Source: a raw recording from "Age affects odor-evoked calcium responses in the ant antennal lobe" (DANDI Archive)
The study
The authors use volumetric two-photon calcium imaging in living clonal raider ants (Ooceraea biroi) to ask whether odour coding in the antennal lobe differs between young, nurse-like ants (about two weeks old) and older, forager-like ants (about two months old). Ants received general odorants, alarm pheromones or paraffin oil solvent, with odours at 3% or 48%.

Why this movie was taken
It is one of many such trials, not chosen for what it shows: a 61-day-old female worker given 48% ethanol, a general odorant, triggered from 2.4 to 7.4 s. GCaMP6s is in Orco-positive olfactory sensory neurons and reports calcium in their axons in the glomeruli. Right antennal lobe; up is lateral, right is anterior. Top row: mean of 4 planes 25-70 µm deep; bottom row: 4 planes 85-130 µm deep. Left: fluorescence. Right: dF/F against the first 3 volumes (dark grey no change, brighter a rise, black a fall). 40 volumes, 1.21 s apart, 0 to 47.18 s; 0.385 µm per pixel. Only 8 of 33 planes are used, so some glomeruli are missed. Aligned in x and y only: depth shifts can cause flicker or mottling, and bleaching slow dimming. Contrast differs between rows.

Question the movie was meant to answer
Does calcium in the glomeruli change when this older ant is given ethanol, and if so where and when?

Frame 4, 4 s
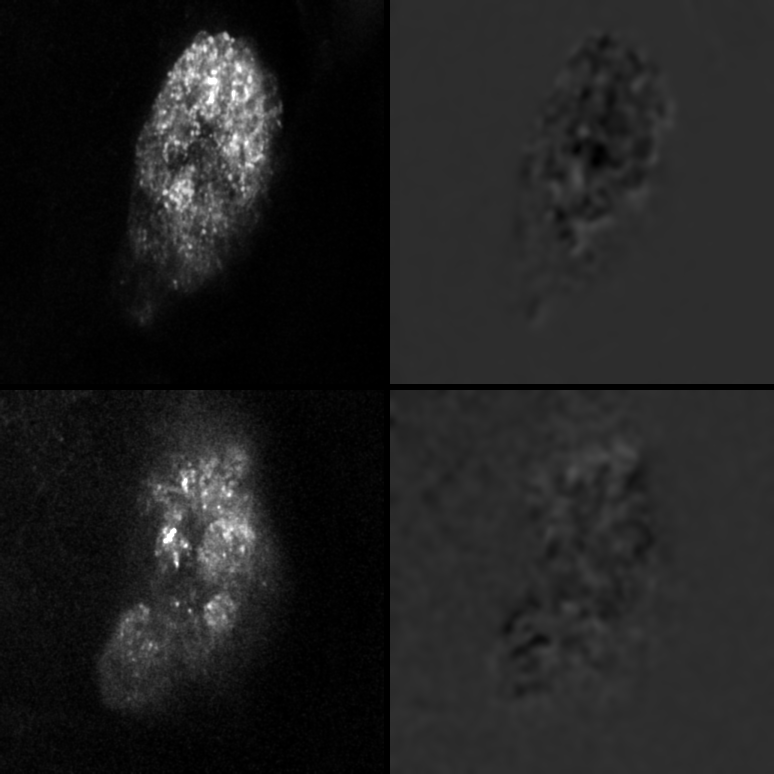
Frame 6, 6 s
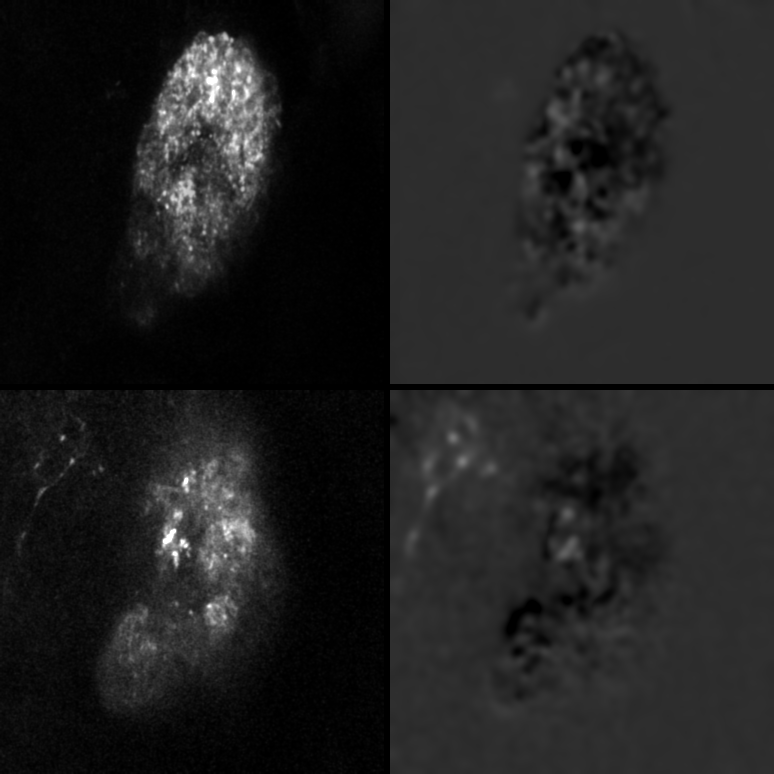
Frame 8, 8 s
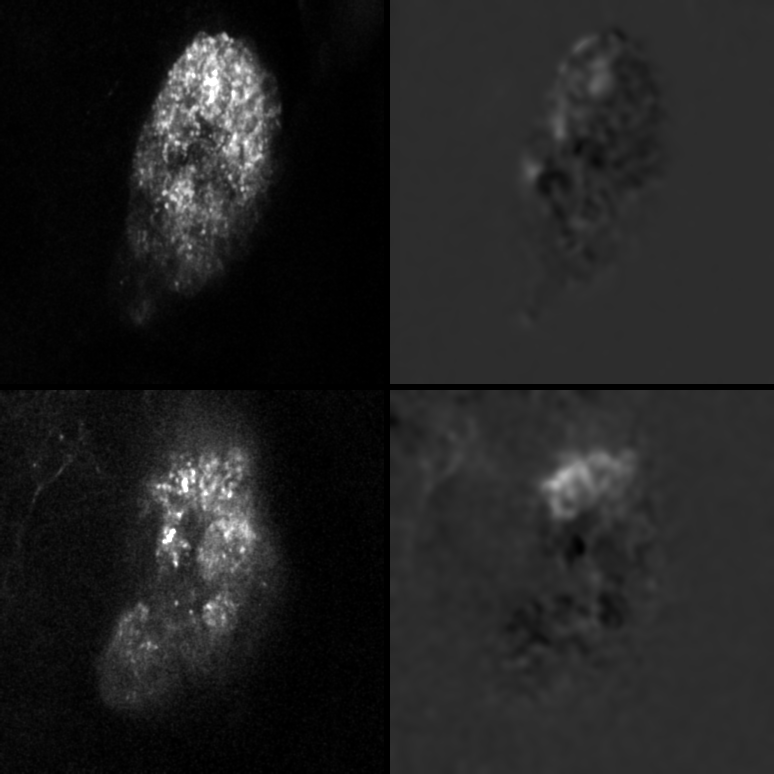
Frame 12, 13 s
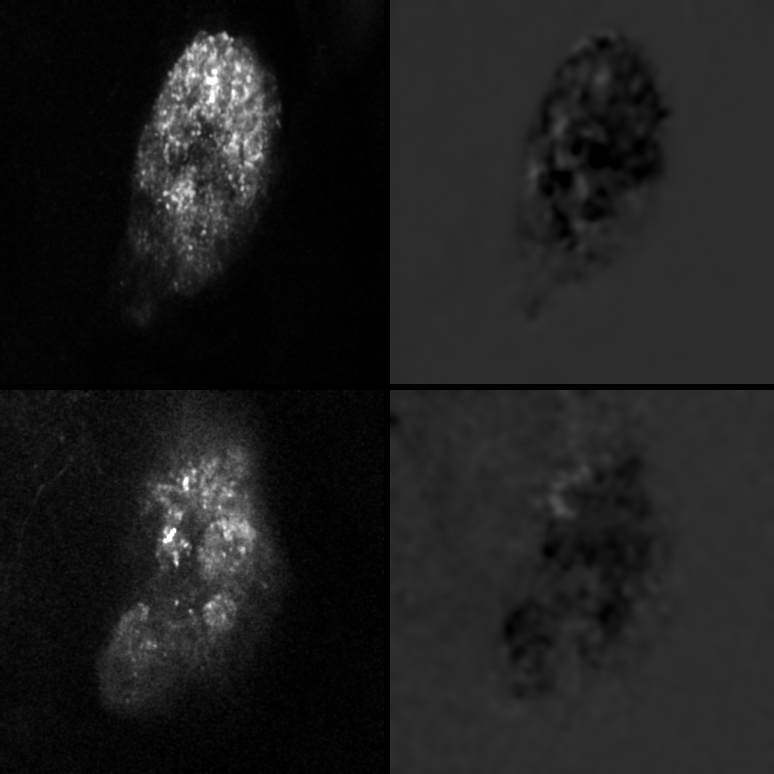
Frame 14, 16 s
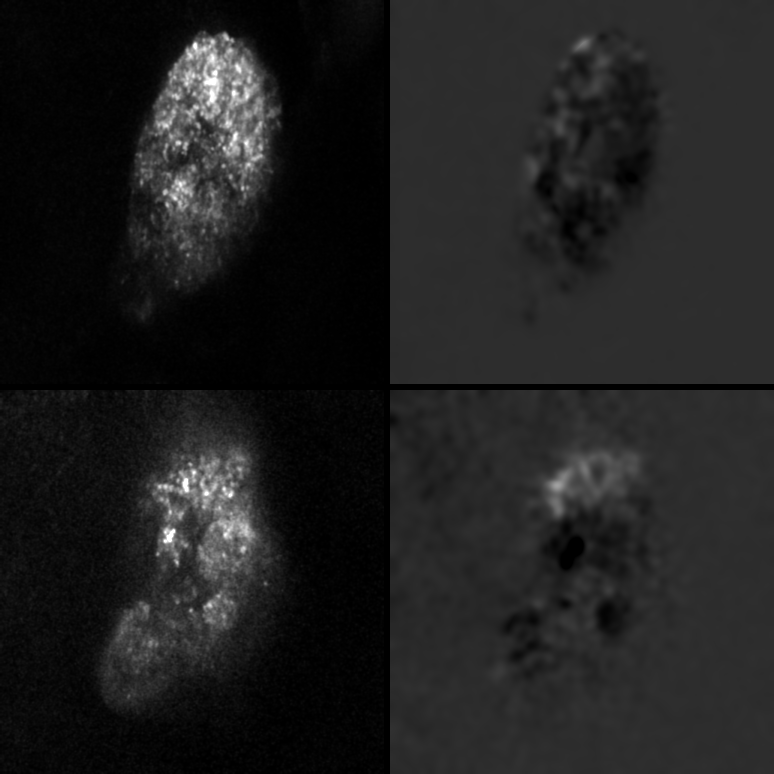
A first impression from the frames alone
A sparse beaded neurite outside the glomeruli gives one sharp, stimulus-timed calcium rise. Seen: the neurite is faintly visible before odour, lights along its length with several beads within one volume at 5 s, stays bright at 6 s and fades to about its pre-odour level by 13 s. The beads stay in place, so it did not simply cross the planes. Notes on this ant's other trials report the same onset volume with ethanol again and a stronger rise with isopropanol. Known: olfactory sensory axons normally end in glomeruli, so a labelled, branching, varicose process outside them is not explained by the background. Inference: it may be off-target expression in a centrifugal or modulatory neuron, or a sensory axon that bypasses the glomeruli. It could report odour, air stream or arousal.

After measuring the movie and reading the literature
Unexpected brain fibre lights up at odour onset
In one ant engineered so that only its smell-sensing nerve fibres should glow with activity, a thin beaded fibre outside the smell centre flared within one scan of odour delivery in all three trials examined, but whether it reports the smell, the air valve or alertness was not tested.

Three tests that would decide this could not be run: looking through all 33 planes, comparing solvent or plain air, and staining the cell. Origin and trigger are therefore untested, and the claim is limited to one fibre in one ant.

Within that limit the fibre is real. Posterior-lateral to the antennal lobe, a thin beaded process is barely visible before odour, then brightens along its length in one volume, at 4.8 s. It does so in the same volume in 3 of 3 trials of this ant, two with ethanol and one with isopropanol. With outlines borrowed from another trial, the steps are 27-34 times the usual scatter. The lobe does not shift at that moment, and the signal decays over 6-8 s, as a calcium transient would. Three of ten pieces flicker in the next volume, so slight movement modulates it.

The first reader thought it returned to its starting level. In fact it falls well below. Earlier activity, perhaps caused by the start of scanning, or partial bleaching could explain this; the lobe and surrounding tissue also dim.

Other ants give limited support. The same fibre is not identified in any of three. One has a labelled cluster that brightens after ethanol, but later, weakly and with possible scattered light. One shows slow waves unrelated to odour, possibly movement. One, at 3% ethanol, shows no clear response. Two of the three contain cell-body-like objects in this region; these could be neurons labelled by accident, or static marker fluorescence.

The best explanation, an inference at little better than even odds, is a central neuron labelled by accident. The nearest paper opened, on Aedes, found spurious labelling across the central brain in an orco-QF2 line with a QUAS reporter, caused by a marker cassette this ant line does not use (PMC11917485). What remains new is a live, stimulus-timed response. The main rival is a sensory axon that bypasses the glomeruli, as in the suboesophageal zone of Anopheles (PMC5063964).

Odour, the diverted air stream and arousal begin together. Isopropanol gave the largest response, but one trial against two cannot separate these. The fibre is not claimed to lead the glomeruli, since some respond as early.

Each picture averages four planes 15 µm apart, so apparent branching may be overlap; averaging alone cannot create a rise locked to the stimulus. The source paper describes labelling as specific to sensory neurons and measures glomeruli and the lobe. No mention was found in the parts read; figures, supplements and the earlier paper were unavailable. It is a sound lead and a caution about labelling.

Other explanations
1. Orco-positive sensory axon bypassing the glomeruli, about 20%. For: Anopheles labellar Orco+ axons reach the suboesophageal zone (PMC5063964). Against: branched form; cell-body-like objects in 2 of 3 other ants (weak, see above). The rest, about 20-25%, is not assignable.
2. Trigger is valve, airflow or arousal rather than odour (compatible with either origin), about 50%. For: same frame in 3 of 3 trials; high level before odour in 3 of 3 trials; slow unprompted waves in 288 (left patch 31 to 45, frames 15-19; 27 to 45, frames 27-30). Against: isopropanol larger than ethanol (202 vs 137 and 115, own masks; 155 vs 101 and 82, borrowed masks), though one trial against two, unknown order; air is redirected through a vial, not switched on. The 288 waves may be movement: a bright blob there dims as they peak, although they do not follow lobe brightness (r = -0.09).
3. Depth shift bringing the fibre into the planes, about 4%. Against: simultaneous rise of pieces, unchanged lobe, same frame in 3 of 3 trials. For: frame-6 dips in 3 of 10 pieces; no access to intermediate planes.
4. Projection or display artefact creating the rise, about 1%.
5. Neuromodulatory neuron: untested guess from varicosities alone.

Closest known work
Nearest: PMC11917485 (passages opened). Aedes orco-QF2 with a 15xQUAS reporter gives spurious fluorescence in several cell types across the central brain, removed by excising 3xP3 markers. Same: labelling beyond sensory axons in an orco-QF2 line. Differs: mosquito, different marker, anatomy only. What is left as new: a live, stimulus-timed response of one extra-glomerular process, in one ant.

PMC5063964 (passages opened): Anopheles Orco+ axons from the labella in the suboesophageal zone; anatomy, normal projection.
PMC3496687 (passages opened): BmNPV ie1 promoter reported not evident in the nervous system, apart from peripheral nerves; other insects, and goes mildly against the ie1 cassette as cause of leakage.
PMC11160473 (passages opened): Harpegnathos; some Or genes expressed in non-neuronal antennal cells; no central fibres.
PMC11265976 (opened): same data, glomeruli only.
Not opened, abstracts only: PMC2841603 (Camponotus lobe imaging); PMC5030083 (Drosophila serotonergic lobe neuron inhibited by nearly all odours, opposite sign); PMC5660842 (bee tyraminergic varicose fibres).

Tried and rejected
- Depth shift: tested indirectly, unlikely but not excluded without the missing planes.
- Mask selection bias: borrowed masks keep the effect.
- Saturation: none in the fibre.
- Projection, averaging and excerpting: each image averages 4 planes 15 µm apart, each aligned only in xy, with 8 of 33 planes used. This can join fibres at different depths, so continuity, 'branching' and the star shape may be overlap. Averaging a fixed set of planes cannot itself make a rise timed to odour in 3 of 3 trials; only depth movement could. Gamma and contrast are fixed within a movie. The full 47 s was analysed, not an excerpt.
- Fibre leads the glomeruli: dropped; some blocks are as early, and volumes take 1.21 s.
- Static landmark control in 275: failed, the puncta were active.
- Repeat in 173: the 40-to-97 rise is at the single best smoothed location, chosen for its rise; the unselected patch rises 24 to 32, while nearby dim tissue also rises about 10-16% (20.3 to 22.3; 5.5 to 6.4), suggesting some scattered light.
- Return to pre-odour level: corrected, it falls below.
- Not run: solvent, air, alarm pheromone, all planes. The last literature search was refused.

